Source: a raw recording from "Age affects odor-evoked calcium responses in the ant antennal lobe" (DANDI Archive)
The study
The authors use volumetric two-photon calcium imaging in living clonal raider ants (Ooceraea biroi) to ask whether odour coding in the antennal lobe differs between young, nurse-like ants (about two weeks) and older, forager-like ants (about two months). Ants received five general odorants, two alarm pheromones or paraffin oil solvent; odours were at 3% or 48%.

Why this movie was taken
It is one trial of that collection, not chosen for its content: a 15-day-old worker (clonal line B; ObirOrco-QF2, 15xQUAS-GCaMP6s, ie1-DsRed) given 3% ethanol, triggered from 2.4 to 7.4 s. GCaMP6s reports calcium in Orco-positive olfactory sensory axons in the glomeruli. Right antennal lobe; lateral up, anterior right, though the picture may be rotated or mirrored. Top row: mean of 4 planes, 25-70 µm deep; bottom: 4 planes, 85-130 µm. Left: fluorescence, contrast set per row. Right: dF/F against the first 3 volumes (dark grey no change, brighter a rise, black a fall). 40 volumes, 1.21 s apart, 0-47.18 s; 0.385 µm per pixel. Only 8 of 33 planes are used, so some glomeruli are missed. Aligned in x and y only; depth shifts can cause flicker or mottling, and bleaching slow dimming.

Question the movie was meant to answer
Does calcium in the glomeruli change around the ethanol stimulus, and if so where, when and for how long?

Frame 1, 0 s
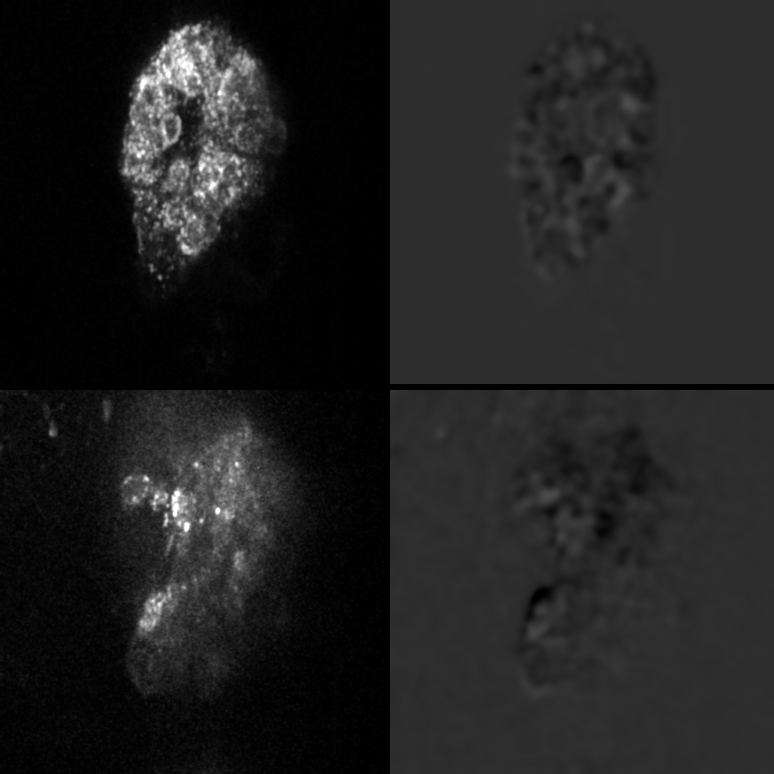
The right antennal lobe is the first odour-processing centre in the ant's brain. Olfactory sensory neurons in the antenna send their axons here, and in insects generally, those expressing the same odorant receptor converge on the same glomerulus, where they synapse onto projection neurons and local interneurons. Clonal raider ants have about 500 glomeruli. Orco is the co-receptor that odorant receptors need to form cation channels; when an odour opens them, the neurons spike and calcium enters their terminals, which GCaMP6s reports. Because only Orco-positive axons carry the sensor, the signal is the lobe's sensory input, not its output. The trial asks which of these inputs a weak general odorant, 3% ethanol, recruits.

At present the axons are at rest, before the trigger. In the shallow planes their terminals pack into rounded, often rim-bright glomeruli around a dim core, probably tracts or neuropil with few labelled axons. Deeper, labelling is sparser, with a few bright clusters and one distinct bright glomerulus. Baseline brightness mixes sensor expression, axon density and resting calcium, so it does not rank activity. No glomerulus shows a coherent rise; the dark crescent beside paler patches at the deep bright glomerulus fits slight tissue movement better than a calcium drop.

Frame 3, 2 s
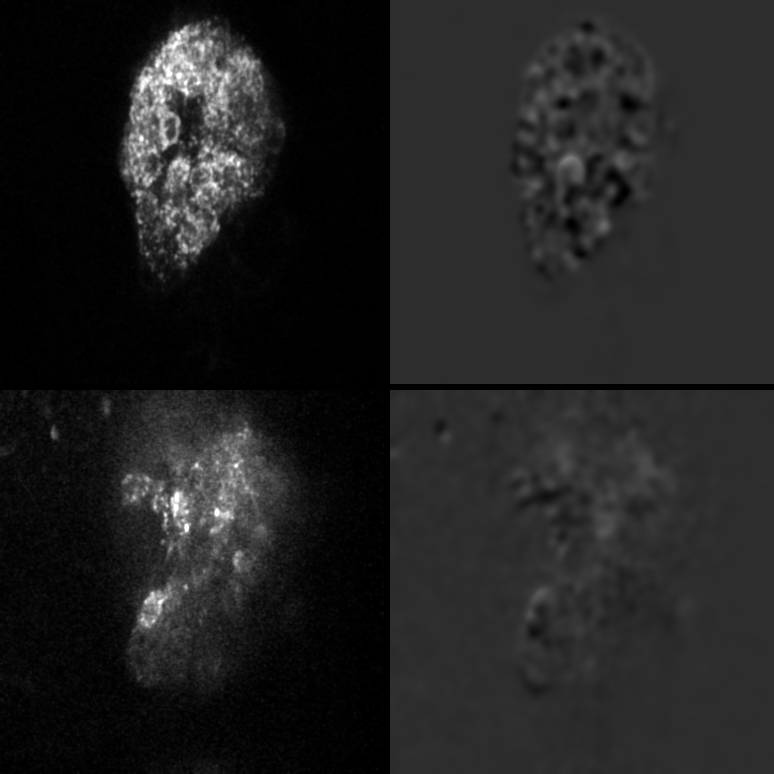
The sensory axons are probably still at rest, although timing alone does not prove it: this volume begins as the trigger opens and is scanned over about the next second, while odour must still reach the antenna, spikes the lobe, and GCaMP6s must brighten. What changes is mostly which slice of tissue is sampled. In the shallow planes, a rounded glomerulus on the narrow-end side of the dim core brightens by more than a third, largely as a crescent, but dark patches appear among its neighbours and several glomerular outlines change. Deeper, the bright glomerulus now shows a ring around a darker centre. A calcium rise should brighten axons within an otherwise stable outline; altered outlines with mixed gains and losses point to a shift in depth, perhaps from muscle or haemolymph movement in the living ant.

This volume is also one of the three averaged as baseline, so the pale glomerulus partly mirrors its darkness in the two earlier volumes. A real input there is not excluded, but it would have to persist or grow in a stable outline.

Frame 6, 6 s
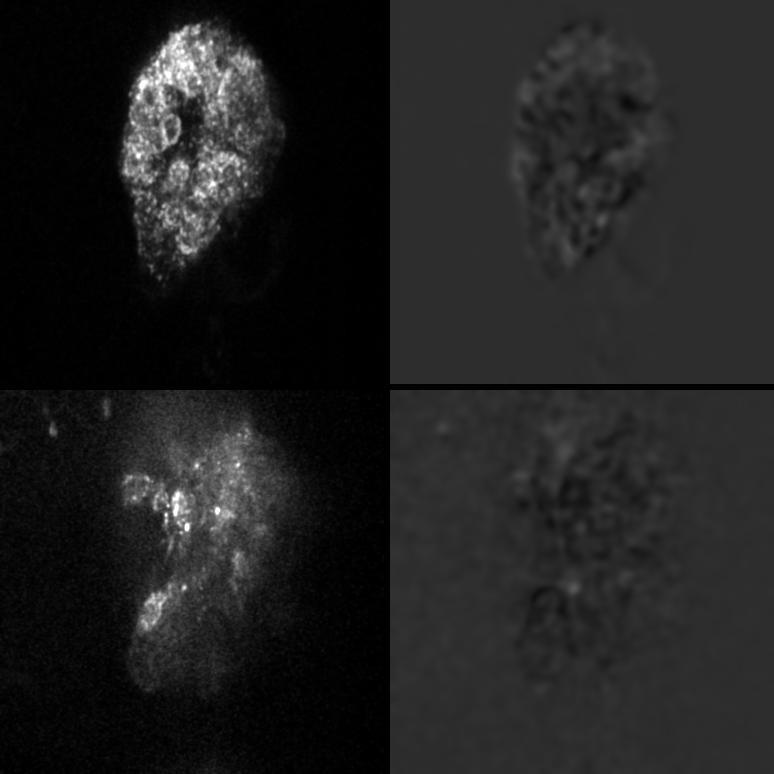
The sensory axons show no strong, sharply bounded response to ethanol, but a weak candidate input appears at 6 s, almost 4 s after the trigger opened. The shallow glomeruli at the lobe's broad lateral end brighten together by about 6%, while the rest of the shallow lobe hardly changes and its outlines have returned close to those before the trigger. In other insects, receptor neuron terminals respond within a few hundred milliseconds, so this would be late unless the odour took a second or more to arrive. A similar small gain at 2 s, when the tissue had shifted, keeps movement possible.

The rounded glomerulus on the narrow-end side of the dim core stays pale through 5 s, then loses most of that gain by 6 s as the tissue settles, which favours a depth shift over calcium. Deeper axons also brighten broadly at 4 s and fall back by 6 s with it.

A tiny bright spot beside the distinct deep glomerulus has lasted two volumes, but it is much smaller than that glomerulus. It is probably a piece of axon brought into the slice, although local calcium entry is possible. Apart from the lateral end, 3% ethanol may engage few Orco receptors, or only unsampled glomeruli.

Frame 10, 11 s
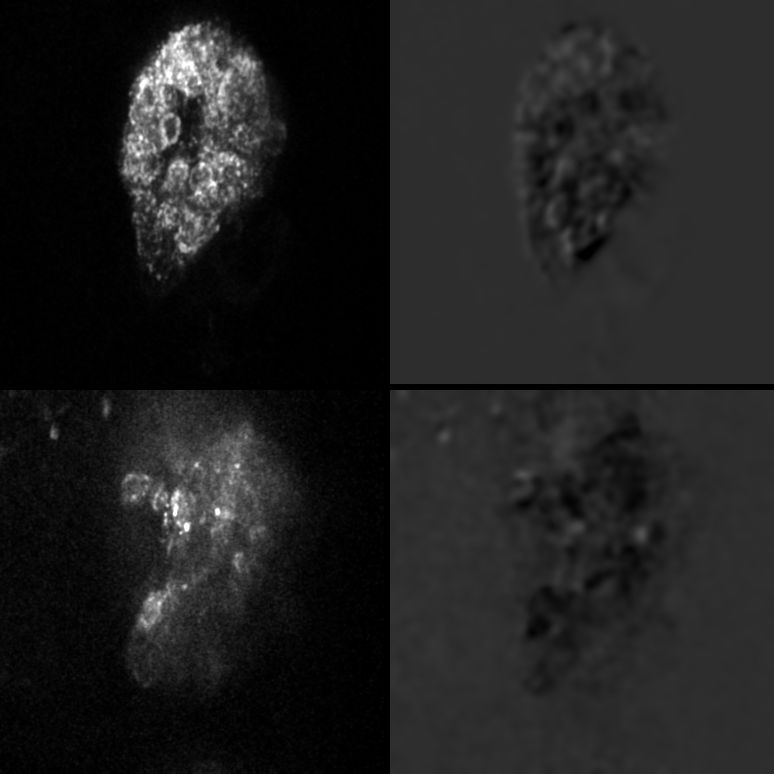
The weak gain at the lateral end of the shallow lobe persists, so a small, broad ethanol input there is possible. Its sensory axons stay about 5 to 9% above baseline through trigger closure at 7.4 s and up to 11 s. In another 3% ethanol trial of this ant, the same end of the lobe also rises first at 6 s, by about 11%, which makes chance movement less likely. Movement is not excluded: the narrow end darkens by 3 to 9% over these seconds, as a slight tilt of the lobe would produce, and no single glomerulus stands out.

Elsewhere no input emerges. The tiny deep spot fades at 7 s, returns at 8 and 10 s, then is nearly gone by 11 s, which fits a piece of axon slipping in and out of the slice. The deep bright glomerulus darkens after 8 s, but at 10 s it carries a pale rim along one side, and a speck outside the lobe also forms a bright-dark pair. Movement explains both better than presynaptic inhibition, as it does the black patch at the shifted shallow margin at 11 s.

Any ethanol-sensitive neurons using ionotropic receptors without Orco would be invisible here, so silence elsewhere applies only to the Orco pathway sampled.

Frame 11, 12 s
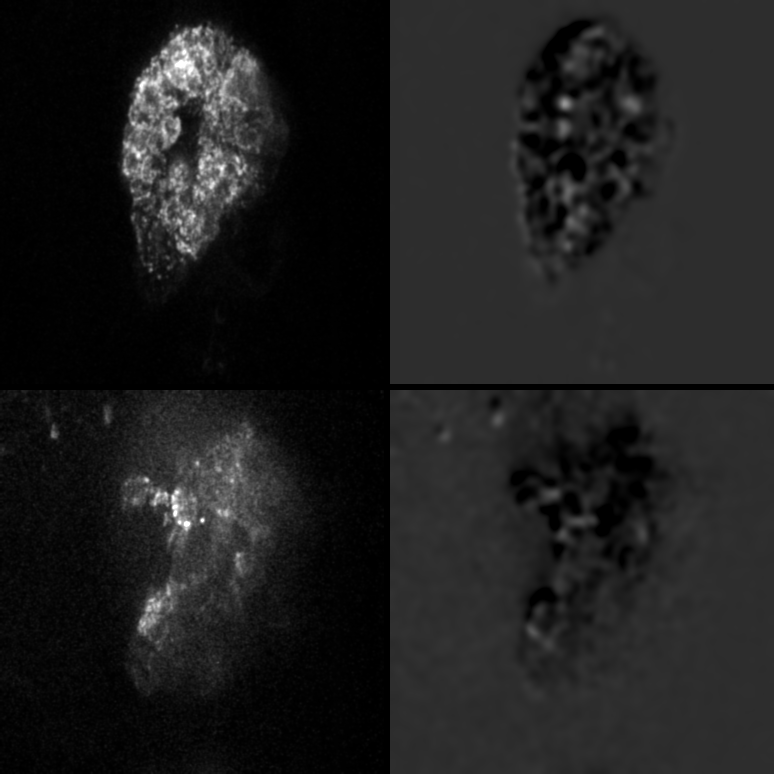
The antennal lobe itself appears to have moved within about a second, some 5 s after the trigger closed, and this displacement removes or hides the weak gain at its lateral end, which drops from about 5% above baseline to more than 10% below it. Whether any calcium rise in those sensory axons had ended can no longer be judged. Sharp gains and losses appear at both depths at once, and specks outside the lobe, beside the deep planes, form bright-dark pairs. Calcium entering particular glomeruli would not displace unrelated structures.

The ring-shaped glomerulus at the flank of the dim core shows why depth matters. Its axons formed a ring around a dark centre at 11 s and now look like a filled patch, while the core changes shape. In honeybees, the receptor axons of one type of antennal sensillum end mainly in the outer part of each glomerulus (PMC4148592), so a slice nearer its cap would look filled; similar wiring here is a guess. Pale spots near the core and at the lobe's far side could hide a small input, but one volume cannot separate it from displacement.

Muscle contraction or gut movement probably shifted the brain; nothing here ties it to ethanol.

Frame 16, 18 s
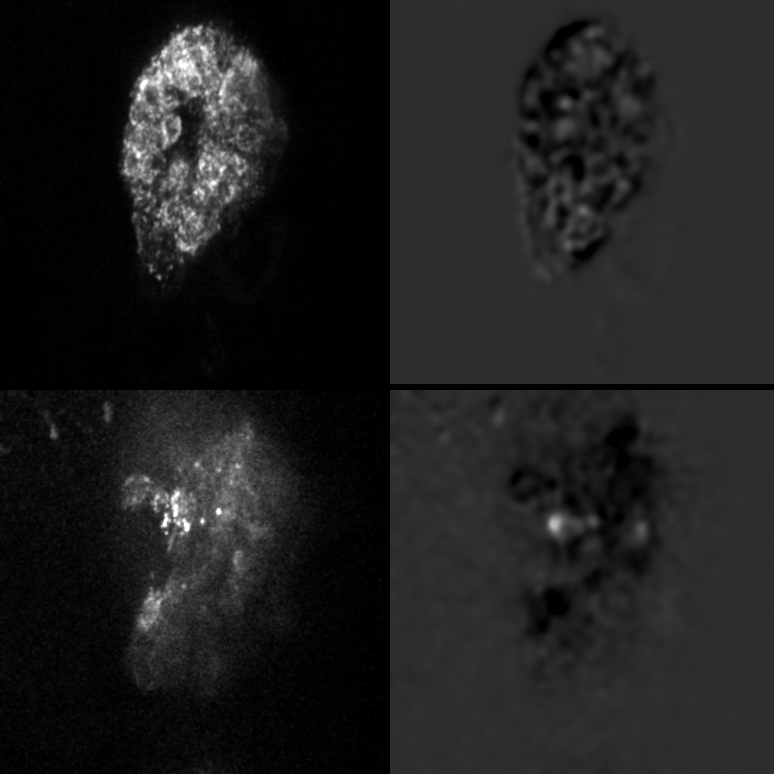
The sensory axons show no new input that can be tied to ethanol; the lobe stays displaced until about 16 s, then partly settles. A displacement held for several seconds fits a lasting change in tissue position better than a single brief twitch. The shallow glomeruli's mixed gains and losses soften by 17 to 18 s, as if their original depth were being partly restored.

The deep axons do show one new, persistent gain: part of the bright beaded cluster, dimmed by about a third at 12 to 13 s, brightens at 16 s and reaches about 60% above baseline by 18 s. This begins more than 8 s after the trigger closed, late for a receptor-driven input. The row of beads, probably axonal swellings, stays in place, while a loop of beads fills in beside it. Meanwhile the distinct deep glomerulus looks smaller and loses its pale rim. New axon segments entering the slice as the lobe settles explain the dimming and the gain most simply. Spontaneous calcium entry in a few terminals remains possible, because faint beads were already present where the loop brightens.

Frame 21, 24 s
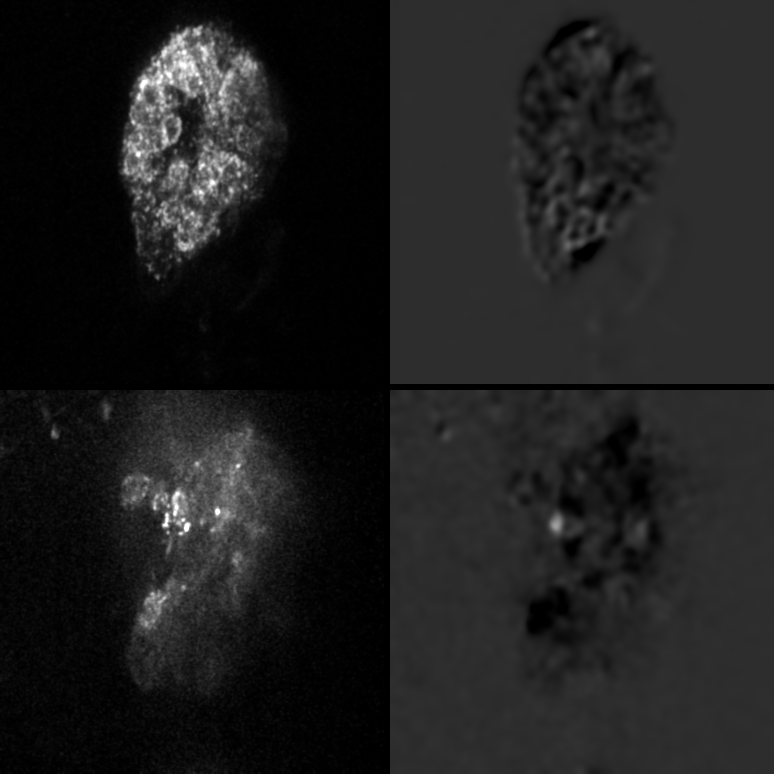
The sensory axons show no new ethanol-locked input nearly 17 s after the trigger closed, while the lobe keeps shifting between depths. In the shallow glomeruli, mixed gains and losses soften at 21 s, return at 22 s and fade again by 23 to 24 s, except toward the narrow end of the lobe, where outlines remain displaced. So the settling is neither smooth nor uniform, as expected if soft brain tissue moves and deforms slightly.

The deep beaded cluster holds its gain throughout, although it looks smaller by 24 s. Its brightest part stays in place, which leaves sustained calcium entry possible, but a neighbouring bead fades and ring-like outlines emerge within the cluster, so newly sampled axons remain the likelier cause. The dark patch at the distinct deep glomerulus is strongest at 22 s, when the shallow pattern also returns; that coincidence favours displacement over presynaptic inhibition, with bleaching perhaps adding to the lasting loss.

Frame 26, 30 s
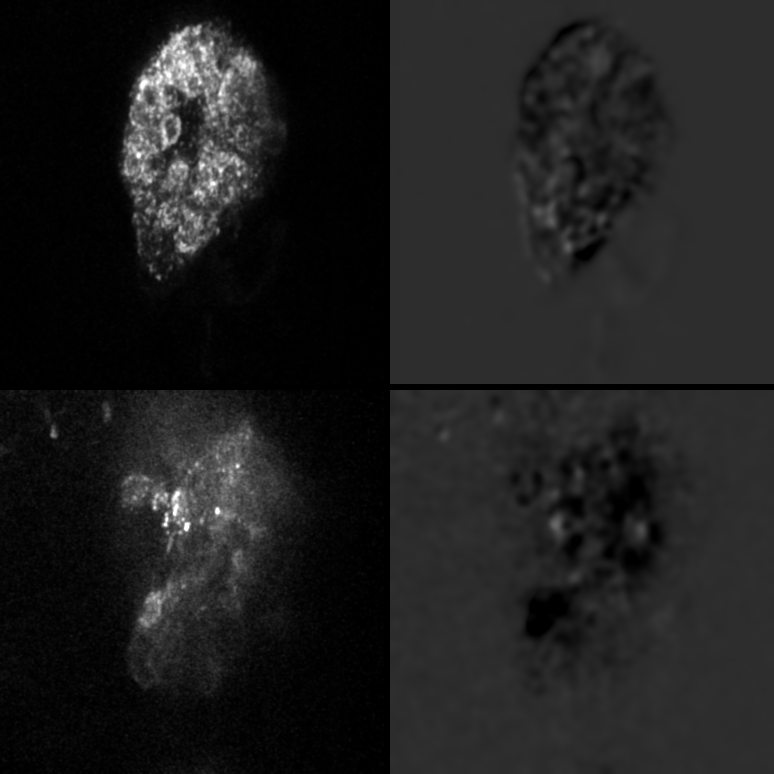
The sensory axons show no new ethanol-locked input almost 23 s after the trigger closed, and the lobe has settled into a slightly different position rather than returning to its starting one. In the shallow glomeruli the mixed gains and losses soften at 27 s, return at 28 s and soften again by 29 to 30 s, so small movements continue. A pale patch near the narrow end at 30 s is too brief to call calcium entry.

The deep beaded cluster keeps its gain but weakens after 27 s. A second pale patch, across the deep lobe, persists while the axons around it darken. The cluster's slow decline could reflect falling calcium, but changing depth explains gains and losses side by side more simply. The distinct glomerulus stays dark throughout; lasting displacement, probably with some bleaching, is likelier than inhibition outlasting the odour by this long.

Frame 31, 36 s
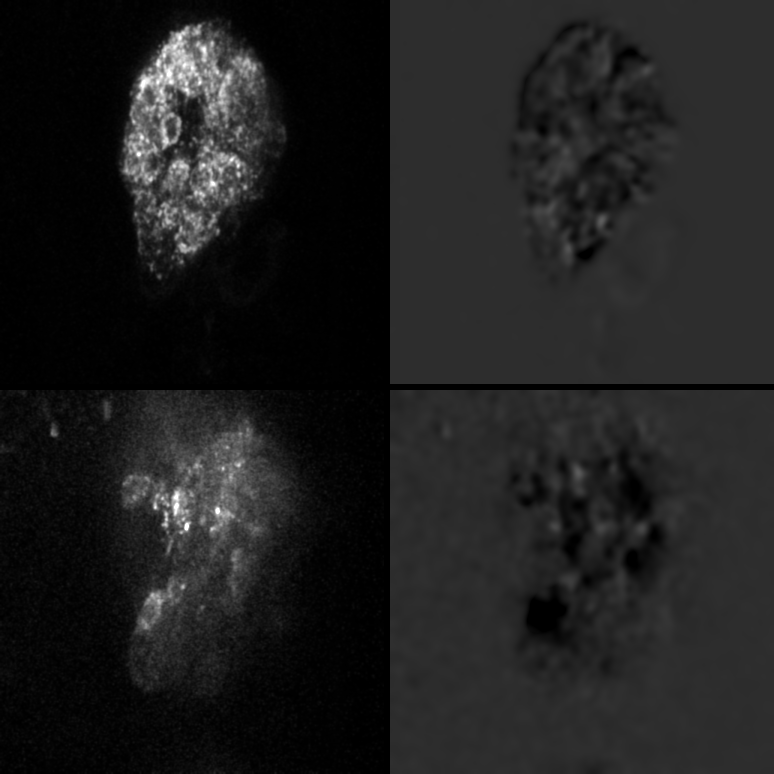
The sensory axons show no new ethanol-locked input nearly 29 s after the trigger closed, and the lobe is probably drifting slowly to another depth. The deep beaded cluster, raised since 16 s, shrinks to a small spot by 33 to 34 s and is almost back to baseline by 36 s. The pale patch across the deep lobe fades over the same seconds, while a smaller one above the cluster strengthens to nearly 30% above baseline, and more beads appear beside a bright bead farther across the lobe. Two gains fading while a third grows and bead patterns change fit a shared shift better than calcium clearance, although slow recovery in a few terminals cannot be excluded.

The distinct deep glomerulus stays roughly a quarter dimmer than at the start even though its rim is as distinct as during the odour. Its axons are therefore fading within a kept outline, which bleaching could partly explain; a lasting depth offset or lower resting calcium could supply the rest. Shallow glomeruli keep only weak, mixed changes, with the displaced margin at the narrow end unchanged.

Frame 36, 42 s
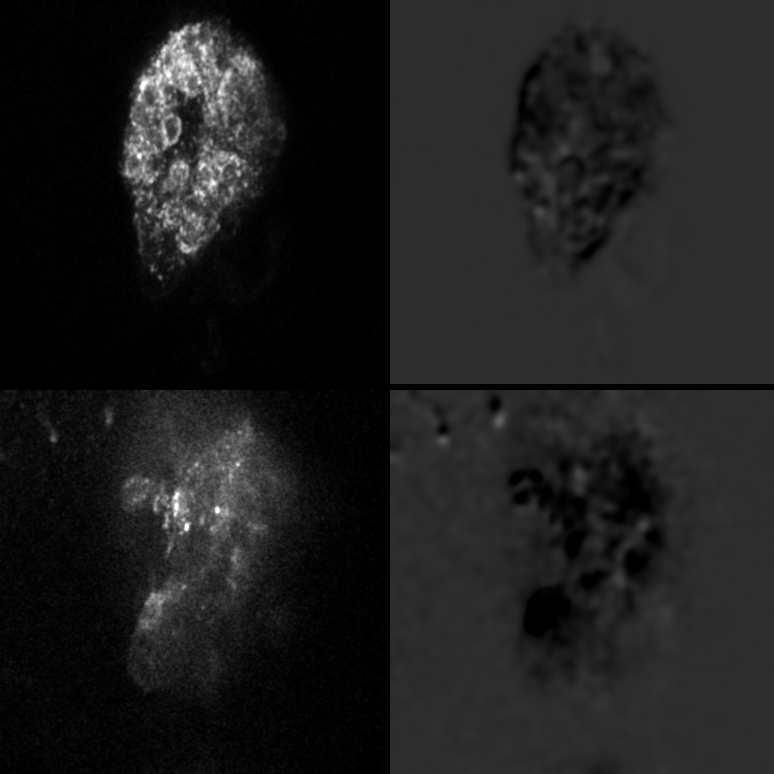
The sensory axons show no new ethanol-locked rise almost 35 s after the trigger closed, and the deep lobe moves further from its starting position. The distinct deep glomerulus keeps its outline and a recognisable rim, but rim and centre both dim by several per cent more, and its dark area widens. The rounded glomerulus beside the beaded cluster darkens in an incomplete ring, and dark patches spread through the axons across the lobe. Specks outside the lobe form bright-dark pairs at 39 s, weaken at 40 s and form them again by 41 to 42 s, so the tissue is probably moving back and forth on top of a slower change.

Movement displaces the specks, but dimming within a kept outline could equally come from bleaching, and a fall in resting calcium in these terminals cannot be excluded; nothing here separates the two. The small pale patch above the beaded cluster persists without growing, and the shallow glomeruli change only weakly, mostly along the margins.

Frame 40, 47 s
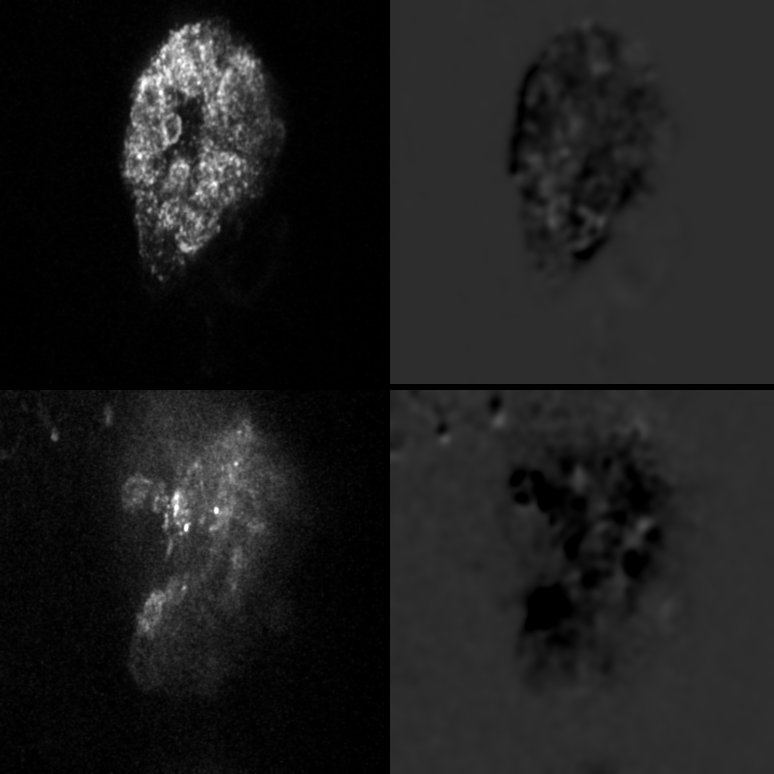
The sensory axons end the trial with no late ethanol-locked rise, almost 40 s after the trigger closed, and the deep lobe remains displaced. The distinct deep glomerulus still shows its ring-like outline at 47 s but is 30 to 40% dimmer than at the start. Its axons are therefore still there; bleaching, a different cutting level and lower resting calcium could each contribute to the loss. The rounded glomerulus beside the beaded cluster keeps its broken dark ring. Specks outside the lobe weaken as pairs at 44 s and sharpen again by 47 s, so movement continues. Shallow glomeruli change only weakly, with faint pale patches toward the narrow end.

Over the trial, the largest changes began after the odour and tracked tissue displacement. The only change timed to the odour is the weak 5 to 9% gain at the lateral end of the shallow lobe from 6 to 11 s, which the displacement then cut off. The sampled Orco inputs thus show no strong response to 3% ethanol, and at most a weak, broad one; solvent trials, more repeats or the 48% dose would test it.

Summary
Olfactory sensory axons carry odour signals from the ant's antenna into antennal lobe glomeruli. When an odour opens receptor-Orco channels, the neurons spike and calcium enters their terminals, where GCaMP6s reports it. Shallow planes show densely packed, often rim-bright glomeruli around a dim core; deeper planes show sparser axons, beaded clusters and one distinct bright glomerulus.

From 6 to 11 s, the shallow glomeruli at the lobe's broad lateral end were together about 5 to 9% brighter, a weak candidate for an ethanol input (trigger 2.4 to 7.4 s). No single glomerulus responded strongly; mixed gains and losses from 2 to 5 s, and again at 8 s, came with shifted outlines. At about 12 s the lobe moved: the lateral gain was lost, gains and losses appeared at both depths, and specks outside the lobe formed bright-dark pairs. It partly settled after 16 s without returning to its starting position. Part of the deep beaded cluster first dimmed at 12 s, gained about 60% by 18 s, held this past 24 s, and was almost back to baseline by 36 s. The distinct deep glomerulus darkened from 8 s and ended 30 to 40% dimmer with its rim preserved. Deep losses spread late, while shallow changes remained weak and mixed.

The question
The movie answers this only partly. The best candidate is the lateral end of the shallow lobe, from 6 s until the lobe moved at about 12 s, so its true duration is unknown. It stands out because the rest of the shallow lobe did not rise, outlines at 6 s were close to those before the trigger, and the same end rose at the same time in another 3% ethanol trial of this ant. It is not proven: the narrow end dimmed from 7 to 11 s, so tilt could contribute, and a similar gain at 2 s came with a shift. For comparison, in another ant 3% ethanol raised one deep rounded glomerulus by about 50% by 5 s in a stable outline; nothing that clear occurs here. The strongest gain, in the deep beaded cluster at 18 s, began more than 8 s after the trigger closed and followed the displacement. Small, brief or inhibitory responses could be hidden by motion, by a baseline that includes a shifted volume, or in unsampled planes.

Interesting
The lateral gain spreads over many glomeruli instead of one. Weak input to several receptor types is possible, but tilt could mimic it (low to moderate confidence in calcium). Depth-corrected ethanol and solvent trials in the same ant would separate them.

The deep beaded cluster stayed bright for well over 10 s from 16 s. This could be spontaneous calcium entry in a few terminals, since faint beads were already there, but new axon segments entering the slice are likelier (low confidence in calcium). Following the beads through all 33 planes with a calcium-independent axon label would tell.

The distinct deep glomerulus lost signal from 8 s to the end while keeping its rim. Bleaching with some displacement is likeliest; lasting presynaptic inhibition is possible (low confidence). Depth-corrected solvent trials, then GABA receptor blockers if the loss persists, would test it.

Many glomeruli have bright rims, and the ring-shaped one at the flank of the dim core looks filled when the lobe shifts at 12 to 16 s. Orco axons may end mainly in an outer shell, leaving the centre to other neurites (moderate confidence). High-resolution stacks with synaptic and projection-neuron labels would show this.

